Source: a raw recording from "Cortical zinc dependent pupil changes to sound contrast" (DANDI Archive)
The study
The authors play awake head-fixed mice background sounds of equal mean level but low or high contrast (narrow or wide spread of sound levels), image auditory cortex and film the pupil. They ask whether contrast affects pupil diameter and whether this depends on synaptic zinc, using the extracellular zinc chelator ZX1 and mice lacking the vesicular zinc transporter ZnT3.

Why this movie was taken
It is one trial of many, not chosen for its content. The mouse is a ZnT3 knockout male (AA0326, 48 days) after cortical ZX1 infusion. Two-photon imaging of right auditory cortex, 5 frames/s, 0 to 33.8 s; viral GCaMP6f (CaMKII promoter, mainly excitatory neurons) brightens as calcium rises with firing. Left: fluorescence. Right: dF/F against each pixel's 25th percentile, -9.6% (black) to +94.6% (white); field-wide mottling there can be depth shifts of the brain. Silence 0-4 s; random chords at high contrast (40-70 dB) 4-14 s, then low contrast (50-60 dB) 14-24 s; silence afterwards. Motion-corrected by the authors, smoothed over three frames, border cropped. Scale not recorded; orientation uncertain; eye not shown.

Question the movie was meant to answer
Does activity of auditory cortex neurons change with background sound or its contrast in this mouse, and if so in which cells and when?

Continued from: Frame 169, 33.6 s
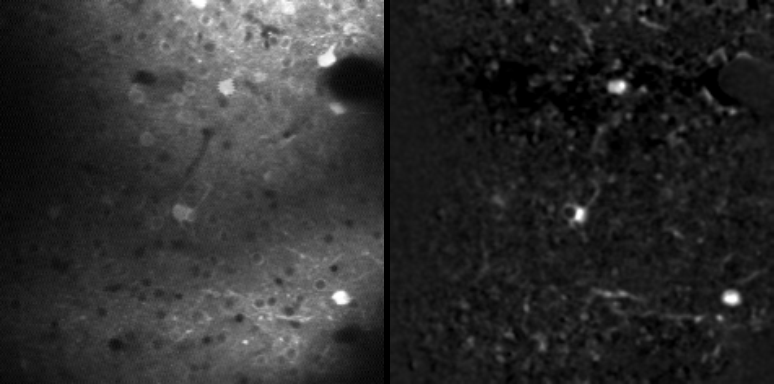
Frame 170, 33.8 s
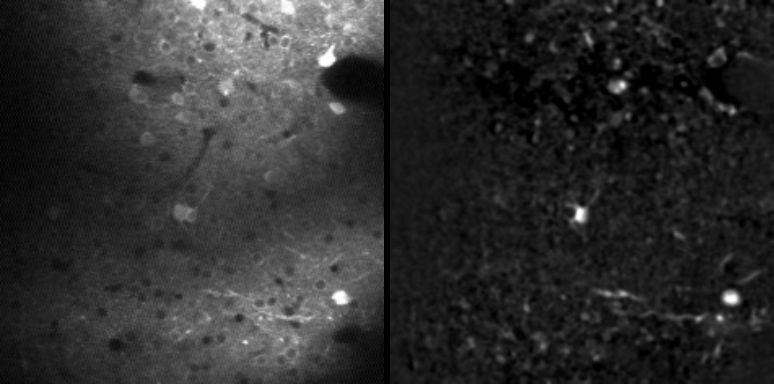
The imaged slice of auditory cortex begins to settle after the jolt, while the neuron near the smaller vessel keeps its calcium high, now just over 8 s after its rise began. Its soma barely changes as other structures shift, again favouring continued firing.

The soma at the site of the initially brightest neuron dims and loses its serrated edges as pale neurons beside the round vessel return, so it was probably carried through the slice, though some firing is possible. It is much dimmer than at the start, in keeping with raised calcium then. The process of the neuron adjoining the mid-field soma shortens. Neurites near the smaller vessel stay visible, so the return is incomplete.

Over this trial, no clear population response followed sound onset or the contrast switch, but a weak, widespread rise accompanied sound offset and outlasted it by about 2 s; movement could hide modest responses elsewhere. The clearest single-cell activity is one neuron's, starting about 1.6 s after sound ended; a single trial cannot link it to sound or zinc.

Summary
Excitatory neurons of auditory cortex report firing through calcium binding GCaMP6f. Throughout the trial the imaged slice moves in depth, probably with the awake mouse, so somata, vessels and neurites appear and vanish together: in silence (0.8 to 3.6 s), during high contrast (4.6 to 13.4 s), during low contrast (notably 18 to 23.8 s) and afterwards. Comparing moments when the slice shows the same structures separates some real activity from focus. In the early silence one soma near the large vessel has raised calcium (about half as bright at a matching slice near 11 s), and fine fibres and a small pale soma are probably active until about 4.4 s. That soma brightens again at 22 to 24 s. A tiny spot is bright from about 14 to 23.8 s.

As sound ends, diffuse signal rises across the field, peaks at 24.2 to 24.4 s and fades by about 26 s. The neuron near the smaller vessel then begins to rise at 25.6 s, is intense with visible dendrites at 26.0 s, and stays high to 33.8 s, even when surrounding tissue is near baseline depth (31.4 to 32.0 s). It probably fires repeatedly. Its dendrites and separate neurites flash together near 26.8 and 30.6 s.

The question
The movie answers this only partly. No clear population response follows sound onset (4.0 to 5.0 s) or the contrast switch (14.0 to 15.0 s). Sound offset is accompanied by a weak, widespread rise, about 4% above matching slices at 24.2 to 25.0 s, where comparable checks at other times stay within 1%. Three of five other trials of the dataset brighten similarly at offset, two of them in wild-type mice, so an offset response is likely, although movement coincides with its start. The strongest single-cell activity, from 25.6 s in silence, could be spontaneous or a late offset effect, and one trial cannot tell. The far spot's rise began at about 12.6 s, before the switch, so low contrast did not start it. The eye is not shown, but the trial's pupil record peaks at 22 to 24 s (133% of its pre-sound mean), just after the fastest tissue movements began, so arousal may link movement and brightness. Without control mice the trial cannot test zinc's role, and contrast is confounded with time.

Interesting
1. A diffuse rise follows sound offset but no clear rise follows the onset or switch (fairly sure of the rise, moderately of its cause). In other work auditory cortex neurons respond to sound termination (PMC9525174, PMC8673837); movement or arousal is the alternative. Averaging many trials, with depth measured by a calcium-insensitive label, would decide.

2. One neuron holds high calcium for about 8 s in silence while other somata show no comparable rise. Repeated firing is likely (fairly sure); impaired calcium clearance or unhealthy sensor expression is possible. Targeted recording of its spikes would separate these.

3. That neuron's probable dendrites and distant neurites flash together twice, about 4 s apart, though matching slices between flashes lack them. Shared input or a widespread spontaneous event is likely (moderate confidence). Fast volumetric imaging with tracing would show whose neurites they are.

4. The tiny spot outlasts several depth swings and falls from about 23.6 s, though similar slices earlier showed it bright. Sustained calcium in a neurite is likelier than focus (moderate confidence); slow drift remains possible. Two-colour volumes would decide.

